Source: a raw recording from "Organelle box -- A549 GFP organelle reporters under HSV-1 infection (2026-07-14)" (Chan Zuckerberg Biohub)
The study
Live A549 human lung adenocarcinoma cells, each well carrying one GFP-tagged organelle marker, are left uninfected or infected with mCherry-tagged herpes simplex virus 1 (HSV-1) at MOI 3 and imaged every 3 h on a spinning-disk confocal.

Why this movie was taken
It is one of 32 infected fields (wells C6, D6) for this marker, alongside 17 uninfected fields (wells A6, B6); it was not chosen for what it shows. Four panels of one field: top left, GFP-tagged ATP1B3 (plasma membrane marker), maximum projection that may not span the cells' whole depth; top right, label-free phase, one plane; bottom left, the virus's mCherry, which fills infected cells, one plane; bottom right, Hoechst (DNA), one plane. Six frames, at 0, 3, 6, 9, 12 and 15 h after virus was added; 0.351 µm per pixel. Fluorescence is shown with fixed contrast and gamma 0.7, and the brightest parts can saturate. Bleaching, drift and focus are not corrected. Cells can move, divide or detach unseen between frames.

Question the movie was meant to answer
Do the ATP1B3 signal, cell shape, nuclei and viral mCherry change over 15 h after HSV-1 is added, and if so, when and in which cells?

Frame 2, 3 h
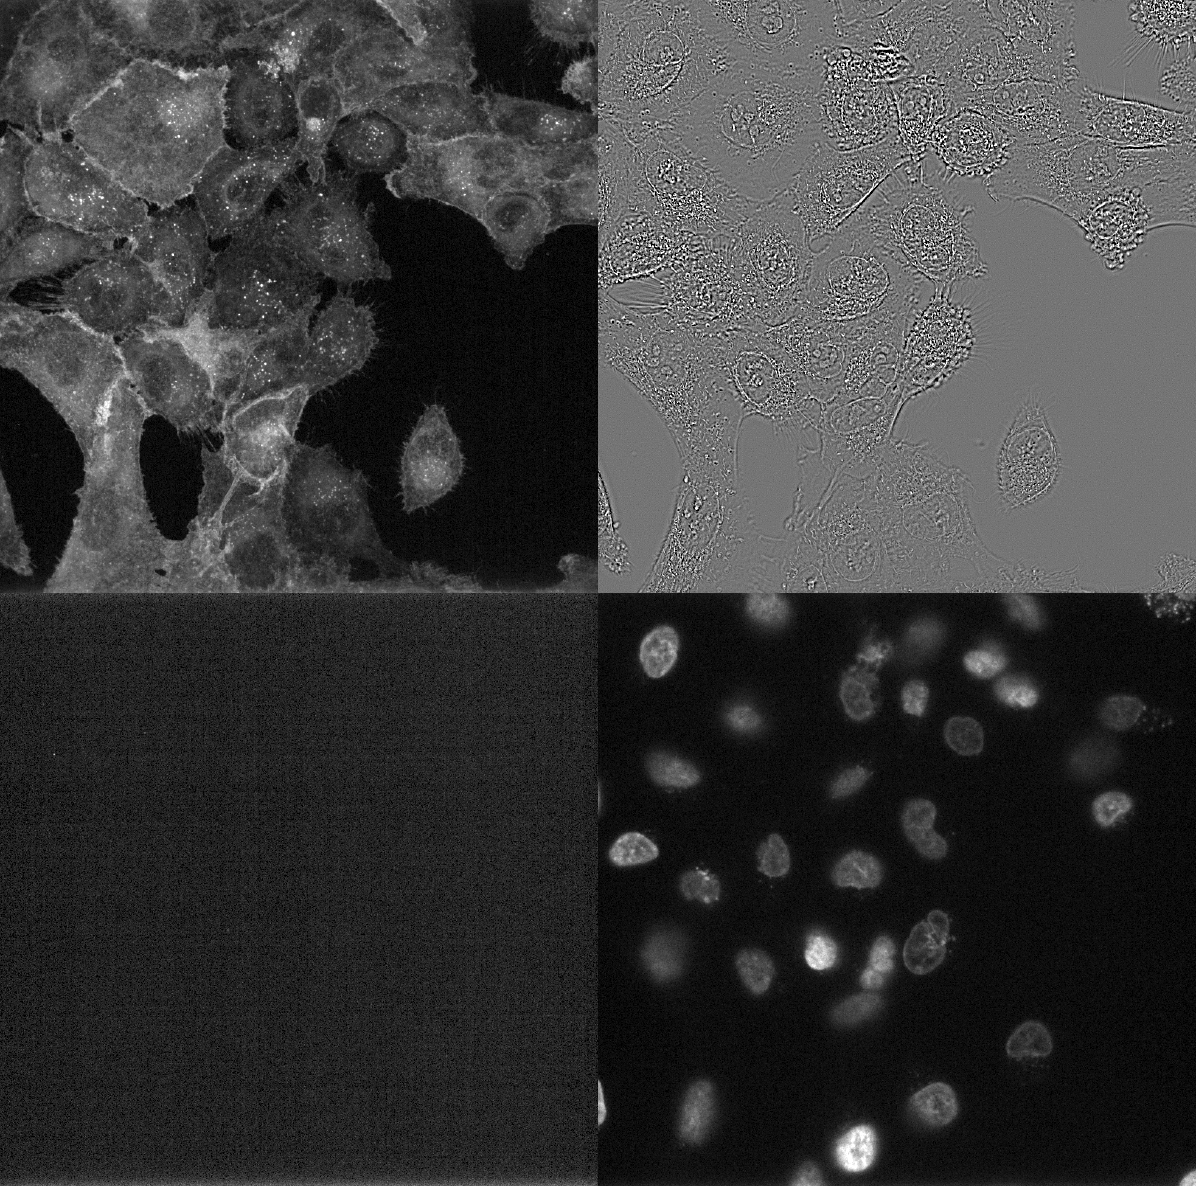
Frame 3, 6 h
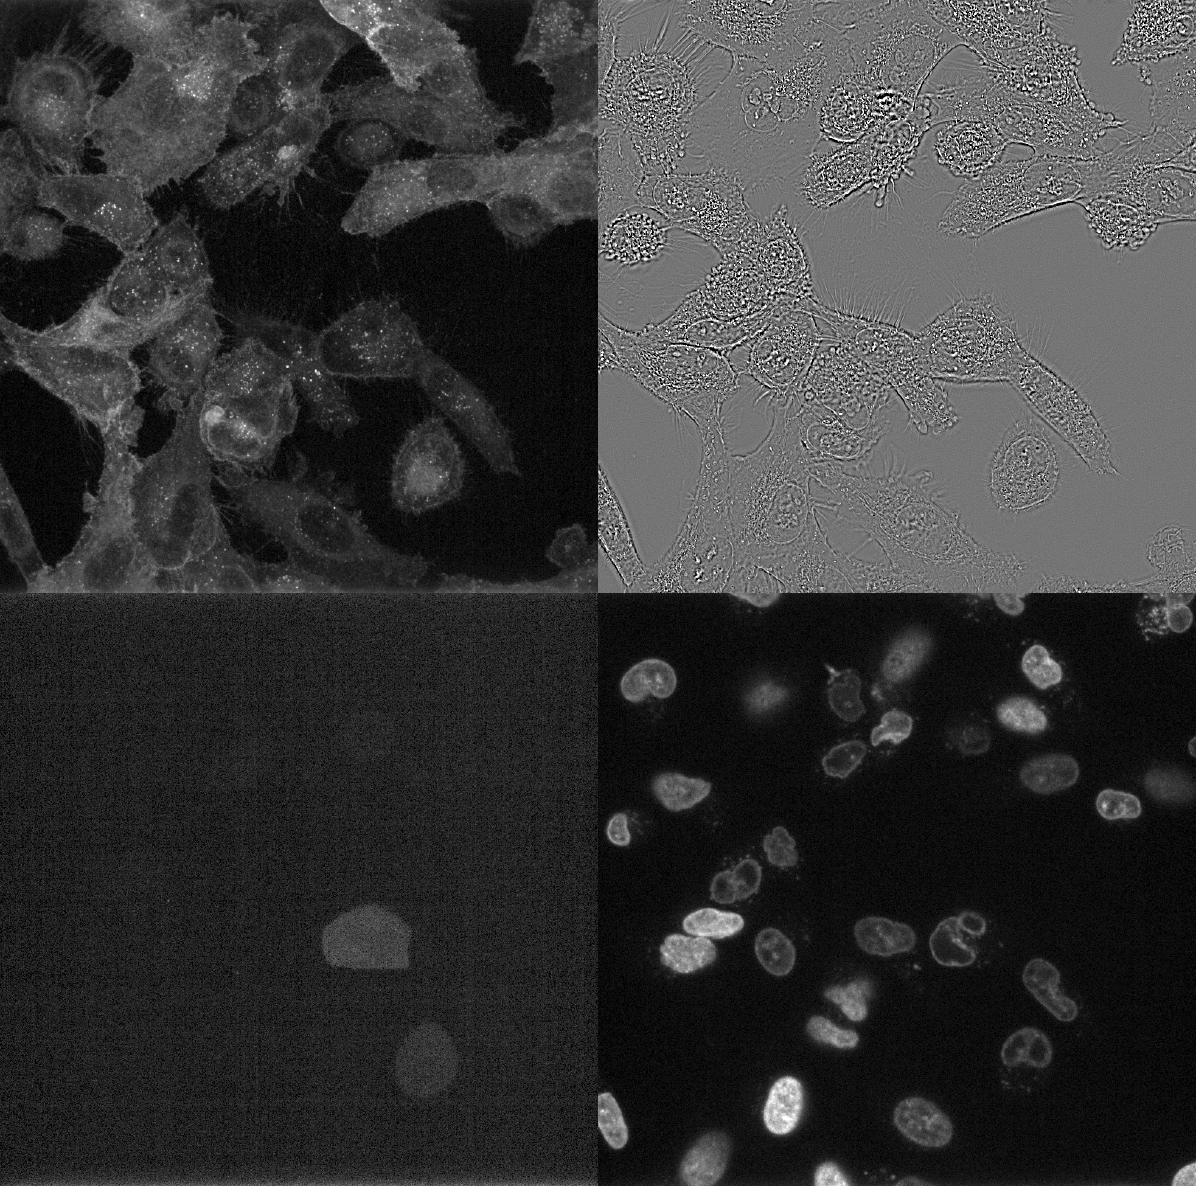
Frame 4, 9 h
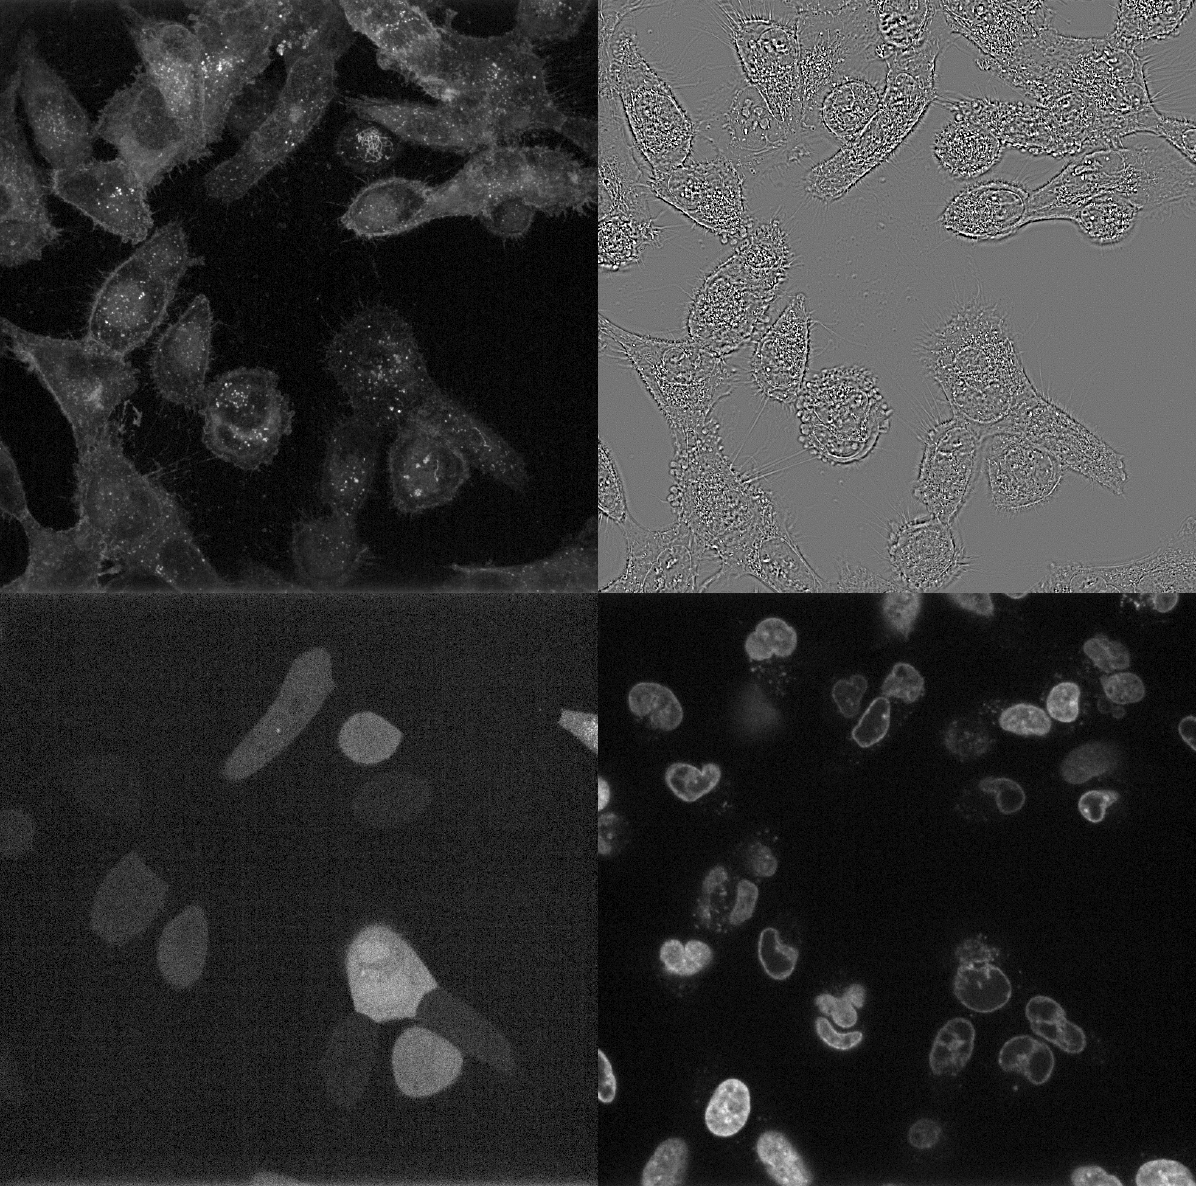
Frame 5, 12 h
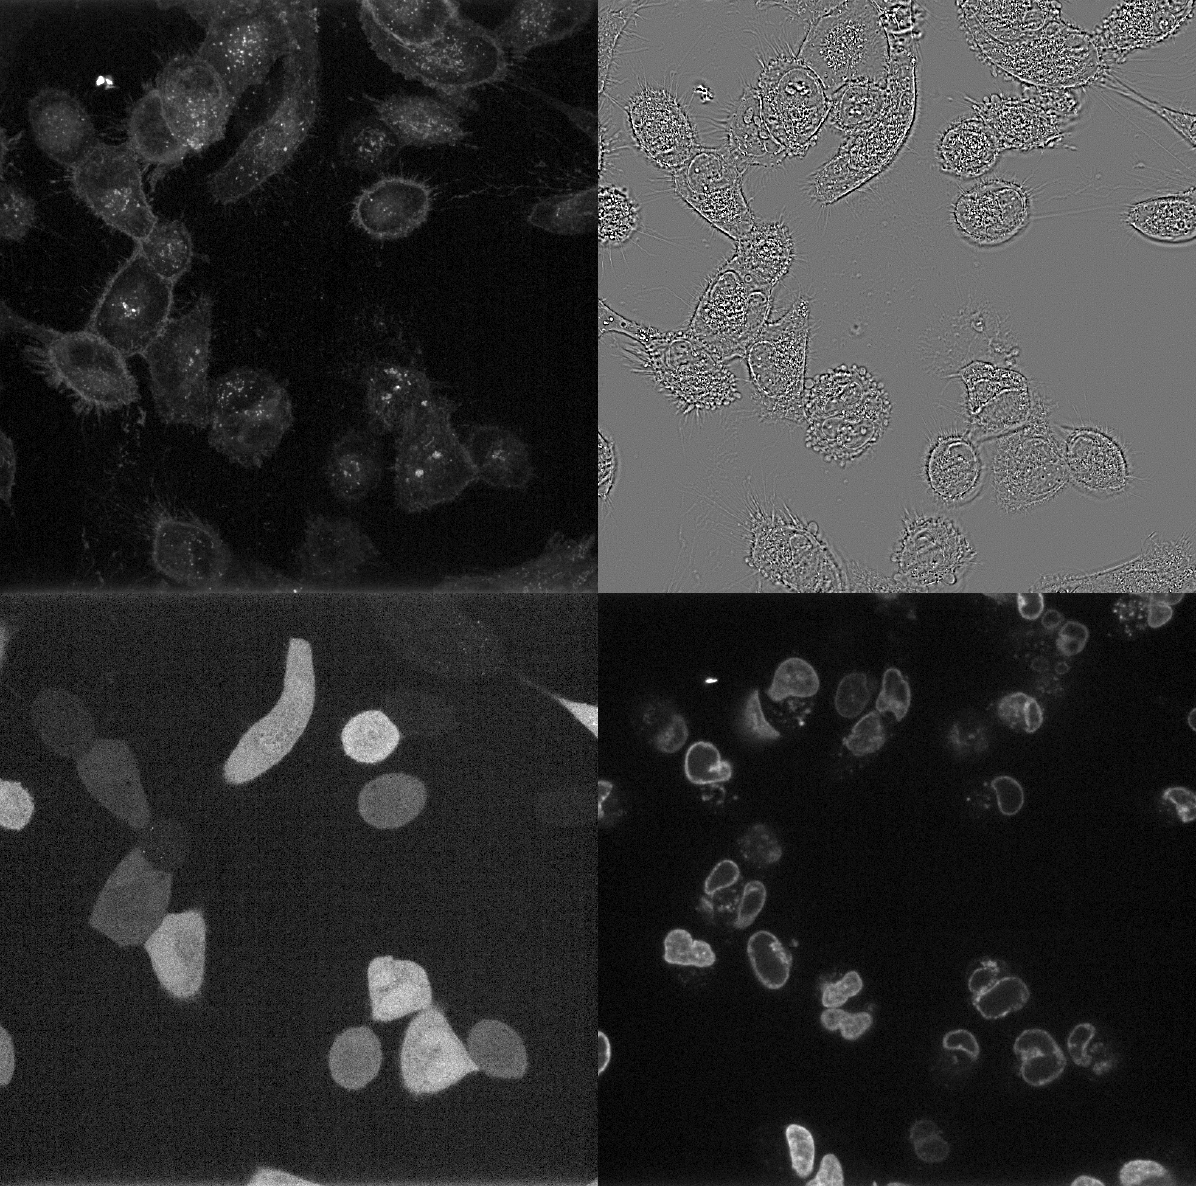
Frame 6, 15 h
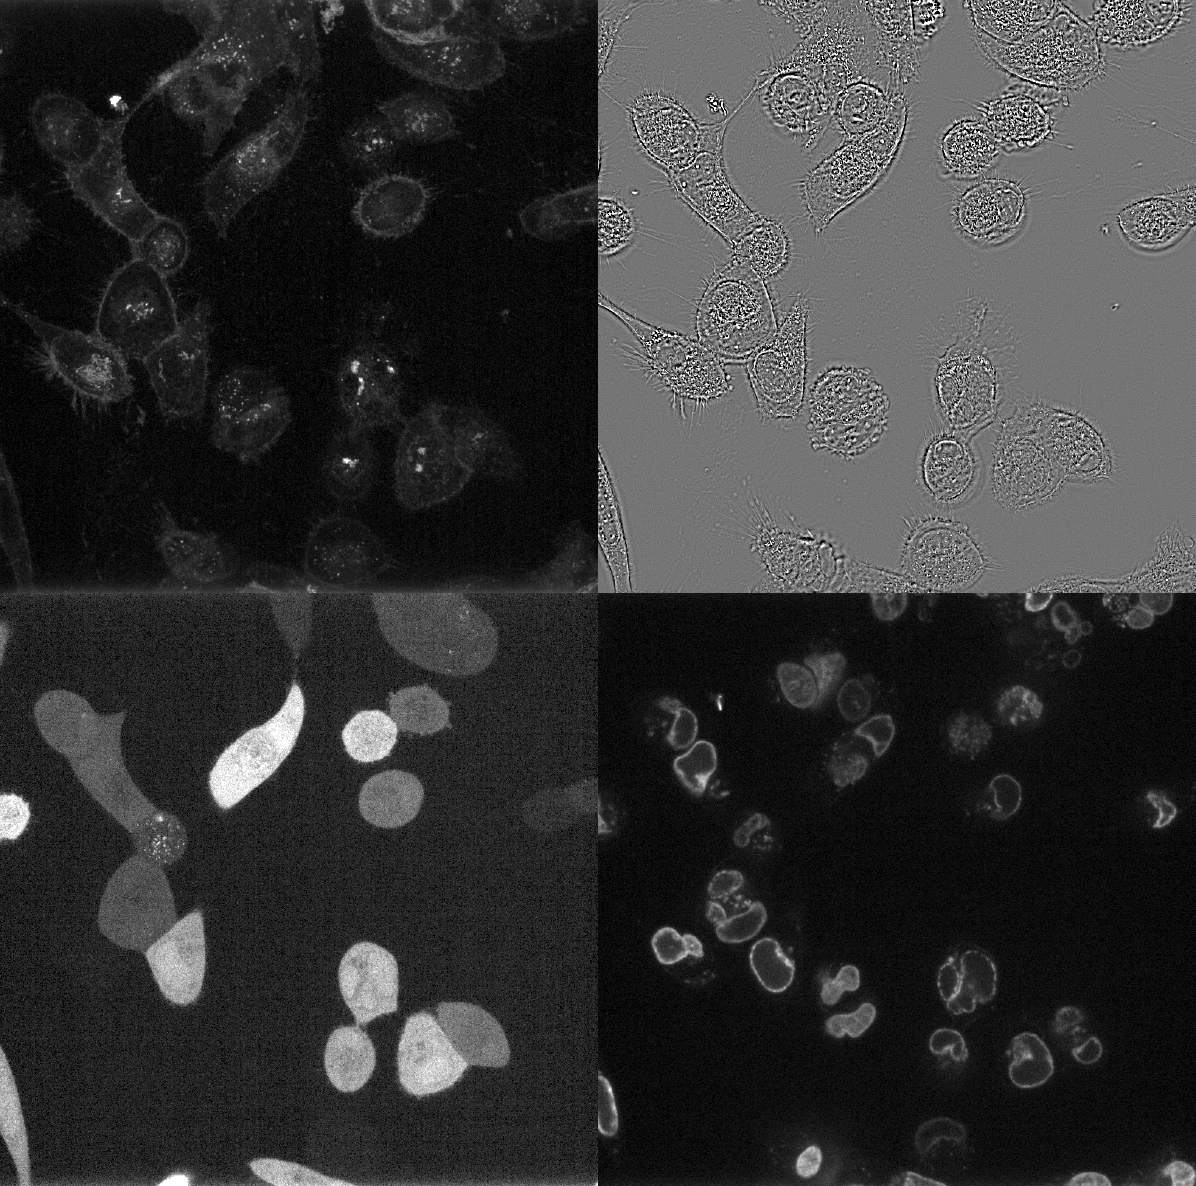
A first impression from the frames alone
A cell with a hollow nucleus and an ATP1B3 cluster but almost no viral mCherry. Seen: within 3 h the nucleus goes from lobed and DNA-filled to a dark interior with a DNA rim, and a perinuclear ATP1B3 patch appears, yet mCherry is only a trace and the surface outline stays bright. Elsewhere a similar nucleus usually goes with strong mCherry. Inference: nuclear takeover can outrun reporter build-up, through low translation, slow reporter maturation or a reporter-defective genome, or this is a different infection course in which surface ATP1B3 is not yet lost. The cell also retracted before either change, so the order here is shape first, then nucleus and trafficking, then reporter. A single Hoechst plane could exaggerate the hollow look.

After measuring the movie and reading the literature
Hollow herpes nucleus with barely lit viral reporter
One herpes-infected cell shows the typical emptied-out nucleus when the virus's red reporter is only just appearing; nine similar dim cells that could be followed all turned redder within three hours, so it looks like an ordinary cell caught early in infection.

What cannot be shown comes first. This cell's later mCherry is unseen because the movie stops at 15 h; no viral protein or DNA was stained; and Hoechst is one plane. The cause is inferred.

In lytic HSV-1 infection, replication compartments expand and host chromatin moves to the nuclear edge (PMC6832731). The reader noticed one A549 cell in which this appeared with almost no viral mCherry.

The pixels confirm it for that one cell. Its Hoechst core/rim ratio falls from 1.59 at 9 h to 0.86 at 12 h and 0.48 at 15 h, with a sharpening rim. A compact perinuclear ATP1B3 patch is seen at 15 h. mCherry is 2 units above background at 12 h and 9 at 15 h, against about 510 in a neighbour. The 15 h trace exceeds glare at matched distances and GFP bleed-through, so reporter is starting to accumulate.

Two of the reader's refinements fail. Edge ATP1B3 falls 115, 98, 78, much like a mCherry-positive neighbour. Shape before nucleus is not resolved: both changes share the 12 h frame.

Is the combination exceptional? In four infected fields 59 of 122 nuclei were hollow at 15 h; in two uninfected fields 1 of 345, or 1 of 40 among sharp ones. Of 35 filled-to-hollow transitions, 6 had mCherry at 13 or less, but the median was 146. So a dim hollow cell is a minority case, and the reverse order also occurs (21 non-hollow nuclei with mCherry above 25 at 15 h).

The useful test is what dim hollow cells do next. Nine of nine tracked cells rose by the next frame, against 41 of 99 equally dim filled nuclei; at mCherry below 13 it was 4 of 4 against 37 of 95. Against this, 7 of 16 dim hollow nuclei could not be tracked, about two of the nine matches are doubtful by eye, and some rings were weak.

The best reading is an ordinary late-starting infection caught just before the reporter climbs. A defective reporter, blocked translation or a separate infection course is not needed, but is not excluded for this cell. Variable HSV-1 reporter onset between cells is published (PMC5671993; PMC10901367).

Could display or processing have produced it? GFP is a maximum projection, so rounding could thicken and brighten the perinuclear patch; that part is not secured. Hoechst and mCherry are single planes, so out-of-plane chromatin could exaggerate hollowing, and reporter outside the plane could be missed, although mCherry fills cells. Gamma was inverted, and no frame averaging was used for the target except a background from the first two frames. Three-hour sampling prevents a finer order.

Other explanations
1. Reporter-defective genome or blocked translation in this cell (about 7%). For: mCherry very low at 15 h. Against: a trace is emerging and 9 of 9 tracked look-alikes rose. Not excluded; the movie ends and 7 of 16 look-alikes were lost.
2. A distinct course with preserved surface ATP1B3 (about 3%). Against: edge ATP1B3 falls as in the neighbour; neighbours also have perinuclear clusters.
3. Single-plane or focus artefact of the nucleus (about 6%). For: one Hoechst plane, rounding cell. Against: closed sharp rim, progressive change, rare in uninfected nuclei. Weakness: only 40 uninfected nuclei are as sharp as >0.25 and 9 as >0.3.
4. Glare or GFP bleed-through as the whole mCherry trace (about 4%). Against: matched-distance and bleed controls.

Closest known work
Nearest: PMC6832731 (opened at passages): live HSV-1 EYFP-ICP4 with Hoechst; chromatin moves to the periphery as replication compartments expand, after about 4 hpi in Vero and 7.5 hpi in B cells. Same: gradual hollow Hoechst nucleus. Differs: reporter is ICP4 itself; no cell-filling mCherry, no ATP1B3, no A549.
PMC5671993 (opened at passages): mCherry-NLS HSV-1 with Hoechst; red onset varies by more than 3 h between Vero cells at MOI 5. Same: asynchronous reporter onset. Differs: nuclear hollowing not compared in passages read.
PMC10901367 (opened at passages): dual-reporter HSV-1; variable delay from first to late reporter. Differs: no nuclear morphology in passages read.
PMC7539533 (opened at passages): HSV-1 remodels the surface proteome via pUL56/GOPC; ATP1B3 not mentioned in passages found, tables not read.
PMC5378911, PMC8673650 (abstracts only): chromatin marginalisation.
Left as new: only the cell-by-cell comparison of hollowing with a dim filling mCherry in this dataset.

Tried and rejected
Rejected: that hollowing always precedes mCherry (at 15 h, 21 nuclei with core/rim >0.85 had mCherry >25; median at first hollowing 146). Rejected: glare alone and GFP bleed alone as the trace. Rejected: spared surface ATP1B3. A gallery by eye showed at least one false 'hollow' detection (C_6_5, 12 h, x51 y115) and metric failures in the tracked set: one visibly hollow edge nucleus scored 1.02, and two next frames were blurred. Counts are therefore approximate.

